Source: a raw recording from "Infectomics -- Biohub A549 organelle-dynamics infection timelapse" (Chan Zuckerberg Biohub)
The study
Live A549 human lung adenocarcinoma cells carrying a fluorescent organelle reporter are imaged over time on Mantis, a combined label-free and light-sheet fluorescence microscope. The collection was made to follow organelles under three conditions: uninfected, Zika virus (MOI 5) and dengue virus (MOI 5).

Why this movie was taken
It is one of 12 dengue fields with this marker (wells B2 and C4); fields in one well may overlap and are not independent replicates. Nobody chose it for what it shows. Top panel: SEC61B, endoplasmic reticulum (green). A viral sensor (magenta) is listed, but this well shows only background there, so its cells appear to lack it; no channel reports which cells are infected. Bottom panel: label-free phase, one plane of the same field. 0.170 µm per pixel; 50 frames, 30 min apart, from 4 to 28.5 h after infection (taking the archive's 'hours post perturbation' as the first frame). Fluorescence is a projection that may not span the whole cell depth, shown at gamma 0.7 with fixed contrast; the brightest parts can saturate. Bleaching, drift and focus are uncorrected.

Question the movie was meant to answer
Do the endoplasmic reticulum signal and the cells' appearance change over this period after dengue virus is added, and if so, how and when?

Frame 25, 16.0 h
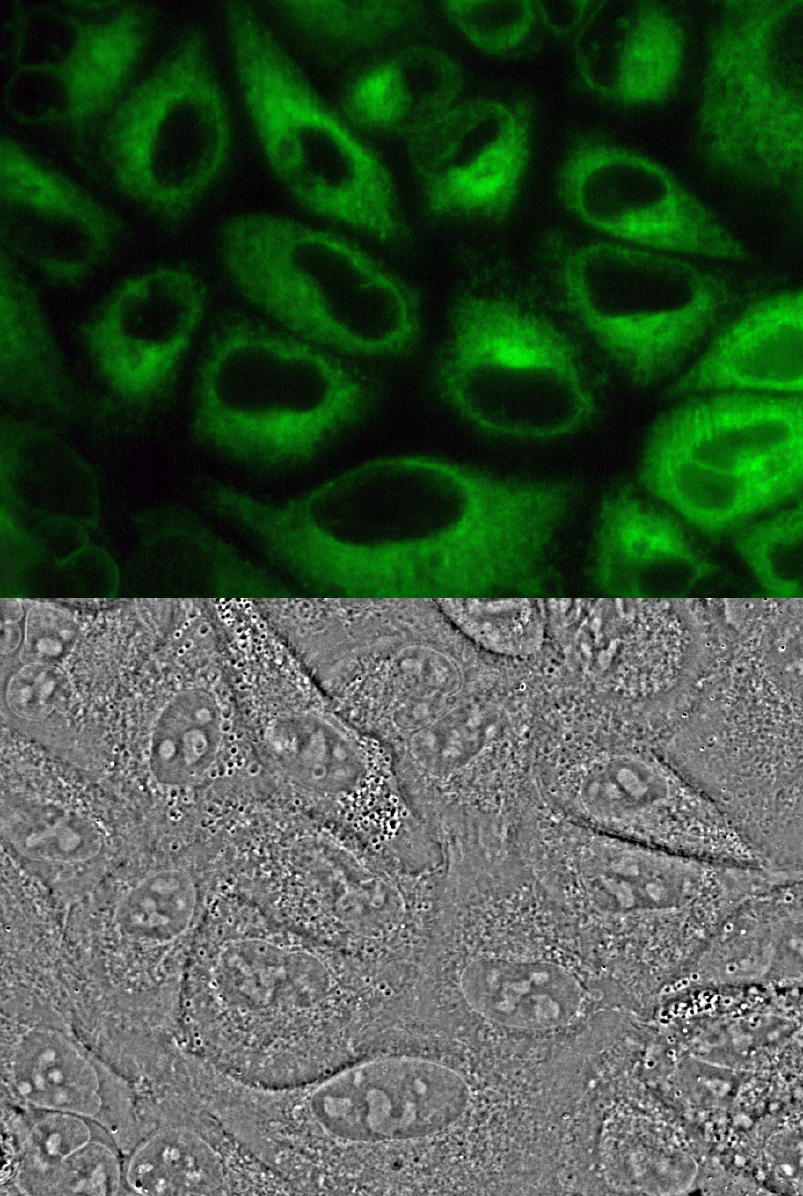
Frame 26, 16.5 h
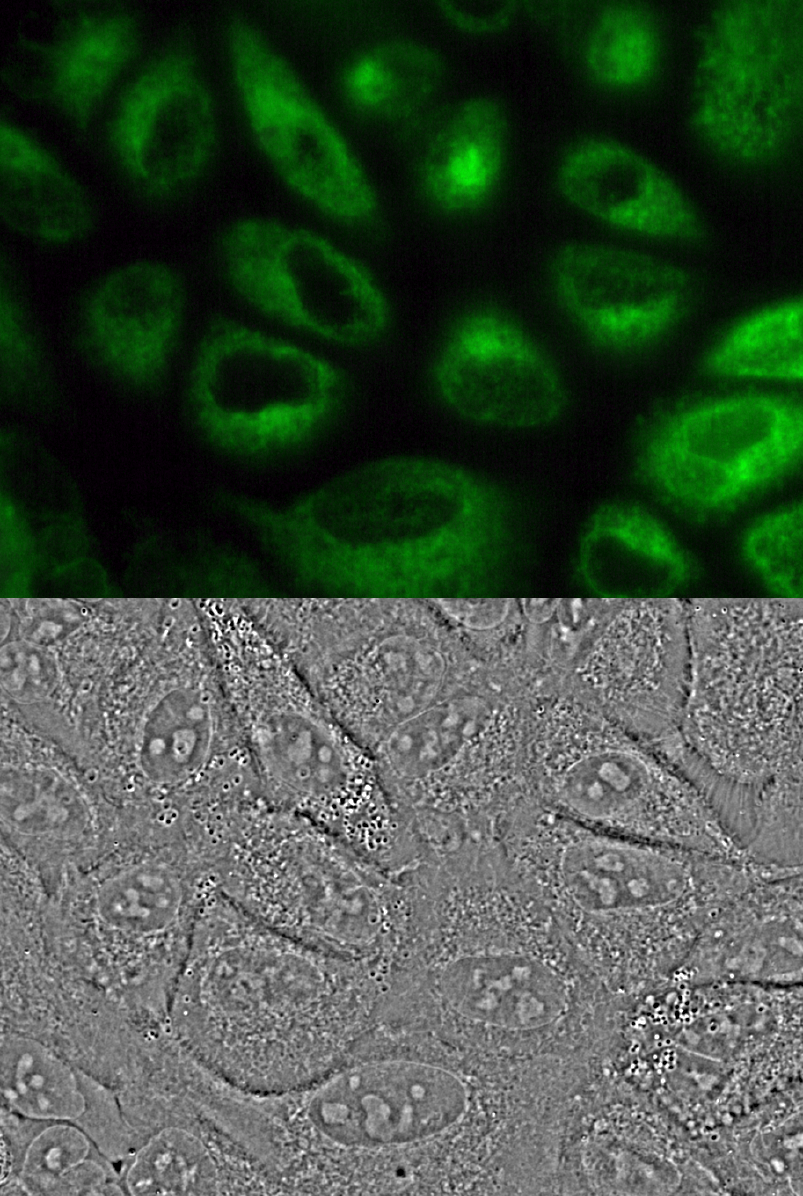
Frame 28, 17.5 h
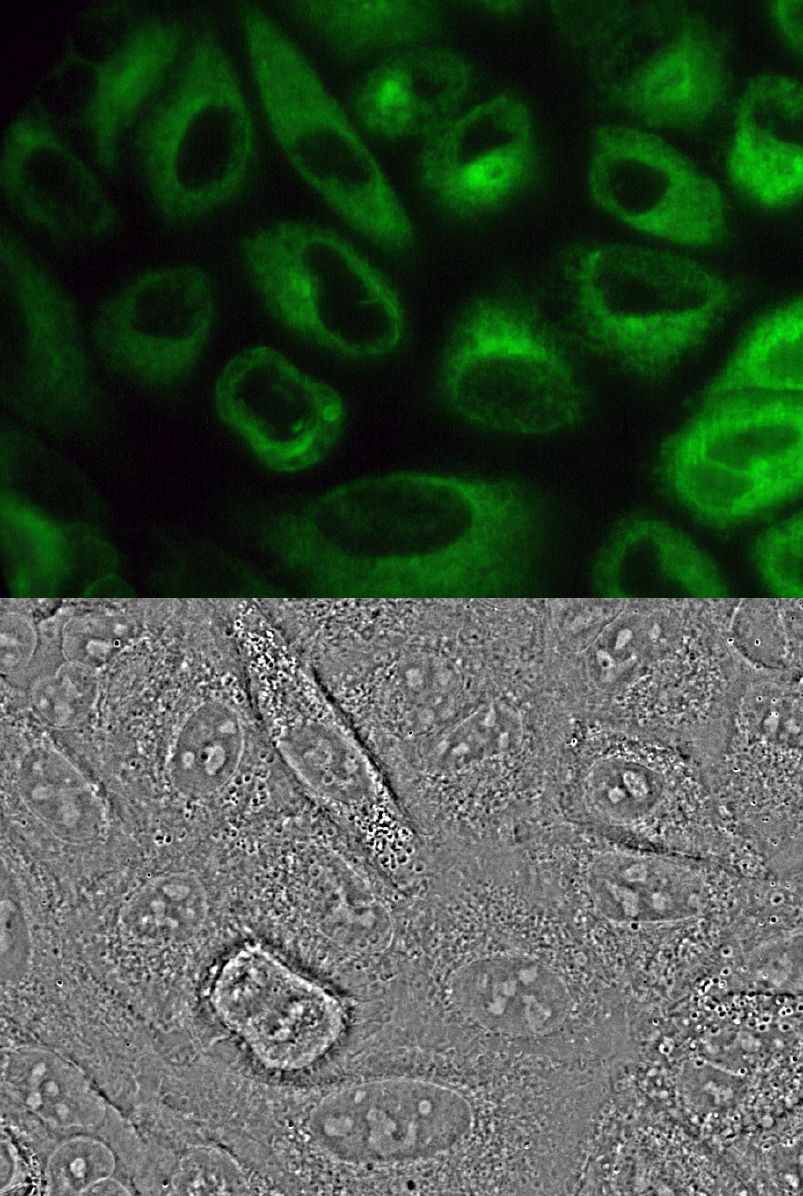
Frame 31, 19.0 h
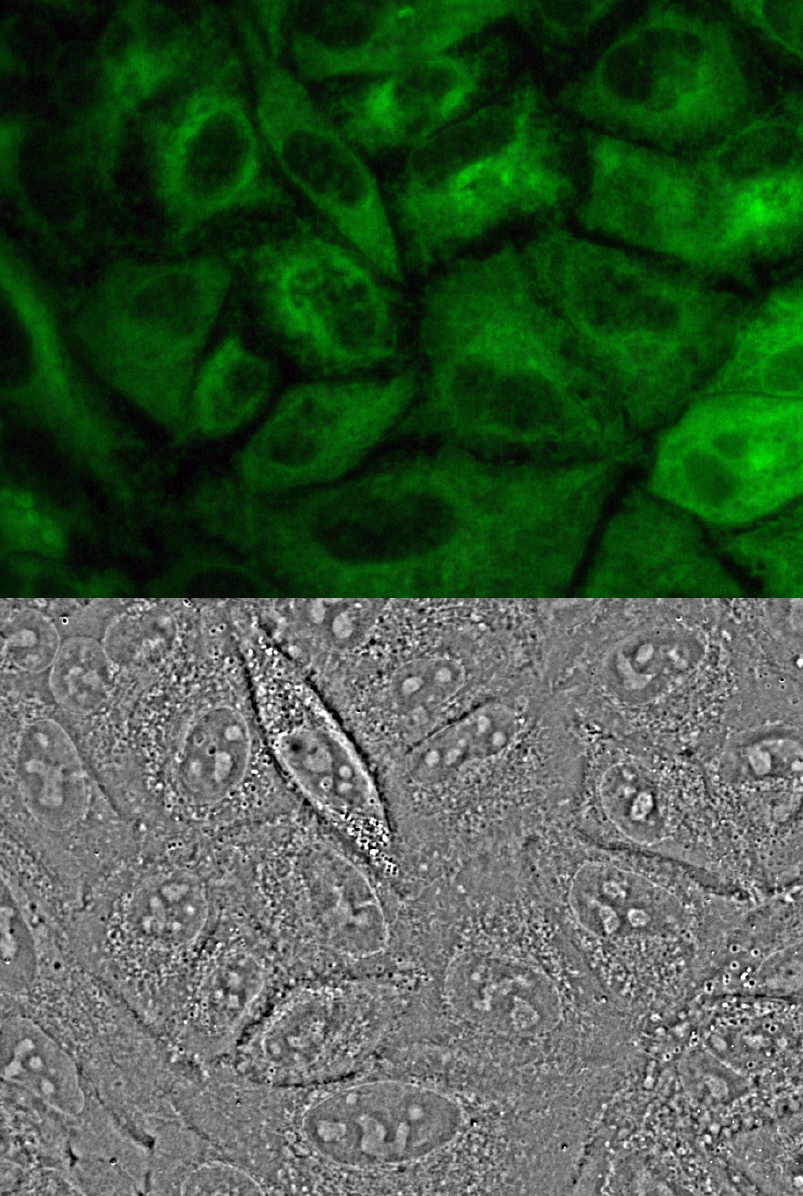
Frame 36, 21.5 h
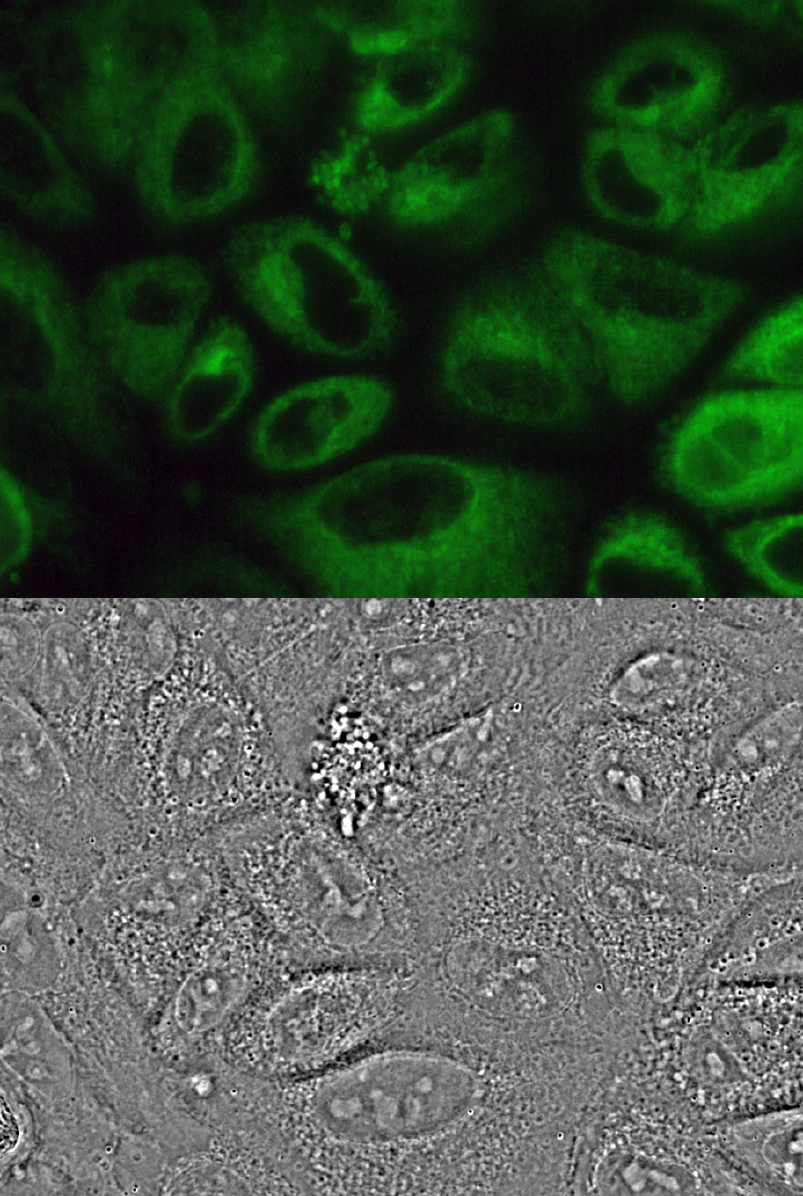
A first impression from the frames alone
Compact juxtanuclear ER and death do not track together cell by cell. Seen: the right-of-centre cell builds one of the strongest compact SEC61B masses (14.5-18.5 h), has largely dispersed it by 20.0 h and is still spread with a nucleus at 28.5 h. The granular cell (dead by 20.0 h) and the upper-left cell (dead by 22.0 h) collapse without a comparable mass beforehand; only the oval cell shows dense ER and later dies. Inference: at field level compaction precedes death, but in single cells it may be a reversible state, a sign of slower infection, or a response in cells that survive. This weakens a simple replication-compartment-then-death sequence and revises the summary.

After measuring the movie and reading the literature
Dense ER clumps loosen in three surviving cells
In one dengue-exposed field, three of three measured cells that formed a dense clump of endoplasmic reticulum beside the nucleus later lost most of its contrast and were still alive when last followed, while two of three measured dying cells had no comparable clump; whether the clump affects survival was not tested.

The decisive test, whether compaction is associated with death over time in focus-matched cells with known infection, was not run: cells are too few and this well has no infection sensor. What follows is description from small counts.

Flaviviruses are known to concentrate endoplasmic reticulum beside the nucleus, and dengue raises perinuclear ER signal. The first reader said that such masses and death do not run together cell by cell. The pixels partly bear this out.

In the main movie I measured eight cells. Three survivors had a dense one-sided mass, and in all three it later lost most of its contrast. In the right-of-centre cell the index fell from 3.7-4.9 to about 2. The loss was not clean: its bright area came back to 77-86 um2 at 21.5-23 h, near the earlier 98, before falling to 27 at 25 h. Focus moves strongly and shifts at frame 31. In focus-matched frames the index still fell in all three, but one daughter's absolute peak barely changed (2.87 to 2.45). The projection may not span the cell, so focus could have produced part of this, and could hide masses in dying cells.

Of the three measured deaths, two lacked a comparable mass. The third, the oval cell, had one that faded to 1.44 just before collapse.

In two more fields of the same well, judged by eye, five further deaths were followed: two after a mass had spread out and three without one. Altogether 3 of 8 followed deaths came after a faded mass and 5 of 8 without one. Two of the three regained a small bright spot just before collapse, and one mass was intermittent. Several deaths, including two of ER-bright cells, were not traced, so these proportions are not estimates.

Masses are not always transient: two cells in dengue well C4 and a bright pair in well B2 kept theirs. Compaction is not shown to be viral either. It exceeded controls at 13-16 h and 26-28.5 h, but two dengue fields were already high at 5-8.5 h and controls exceeded dengue at 21.5-23.5 h. Two of the masses followed division, an ordinary cause.

The first reader's idea that compaction is reversible, or marks survivors or slow infection, is untested. Three cells with faded masses died, which argues against loss as a sign of rescue; three others lived at least eight hours after the main fall, and the recording ends at 28.5 h.

Nearest opened work is PMC10754076, in Zika in the passage read. I found no report of a central mass loosening before death in the passages and abstracts seen, but the search was short. This is a lead, not a result.

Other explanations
1. Ordinary shape effects, re-spreading after division or MTOC-side ER (about 25%). For: B and B2 masses appeared right after division; A's fall coincides with wider ER spread; controls show compaction too. Against: no division of A in the frames viewed.
2. Reversible state or slower infection in survivors, as the first reader proposed (about 15%). For: A, B, B2 alive when last followed. Against: three cells with a faded mass died; follow-up ends at 28.5 h. Needs an infection readout that B2 lacks.
3. Focal plane or projection as the main cause (about 15%). For: plane shifts at frame 31, A's area rebounds at 36-39, B's index at 39-40, B2's peak barely falls. Against: the index of all three falls in matched bins, but these are few frames and a coarse proxy.
4. Masses in dying cells missed because outside the projection or earlier: not excluded; could turn 'no mass' deaths into mass deaths.

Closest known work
Nearest: PMC10754076 (opened, keyword passages only): flaviviruses concentrate host ER into perinuclear main replication compartments; live ER imaging of Zika-infected cells from 16 hpi at 2 h intervals; most scattered compartments disappear as the central ones establish. Same: juxtanuclear ER mass at similar hours. Differs: Zika in the passage read, central mass described as mature; nothing on its loss or on death in what I read. Left as possibly new: loss of contrast of a central mass in single cells, and its lack of a simple link to death.
PMC9640912 (opened, keyword passages): dengue-infected FlavER U2OS cells; nuclear reporter from about 8 hpi, perinuclear ER intensity rises and correlates with it. Differs: intensity, not compactness; no decline or death link in the passages; their rise is opposite in direction to the late fall here.
PMC8699624, PMC7708840 (abstracts only): Zika viroplasm and microtubules; dense central tubular matrices.
PMC3847886, PMC2045667 (abstracts only): dengue ER stress and cell death or UPR in HepG2 and A549.

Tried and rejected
Focus drift as the whole cause: reduced, not excluded. Brightness relative to G: unusable at frames 27, 38, 46-47, where G leaves the plane.
Dengue-specific compaction: not established. Fraction of automatically found nuclei with index >2.2, dengue main/other3/other5/C4 v uninfected other7/other6. Frames 3-10: .06/.19/.24/.07 v .09/.00. 11-18: .10/.31/.50/.27 v .17/.07. 19-25: .32/.47/.51/.48 v .16/.09. 26-30: .26/.56/.43/.29 v .38/.04. 31-35: .24/.61/.33/.19 v .25/.06. 36-40: .11/.14/.09/.00 v .35/.31 (reversed). 41-44: .20/.32/.29/.14 v .21/.14. 45-50: .44/.48/.26/.48 v .14/.15. Excess at 19-25 and 45-50 is clear, but two dengue fields were already high at 5-8.5 h and the sign reverses at 36-40. These are repeated measures from two dengue wells and one control well.
Sensor link in C4: in 1 cell nuclear sensor rose .073->.167 while green max/median in a disc rose 3.1->5.5, frames 19-29; neighbours with brighter nuclear sensor had no comparable mass, which counts against a simple link. Neighbour F, with no early mass, rose to about 2.2 at frames 49-50. Whether dispersal times coincide across fields (frames 30-31, 30, 35), which would suggest a shared focus or handling event, was not resolved.

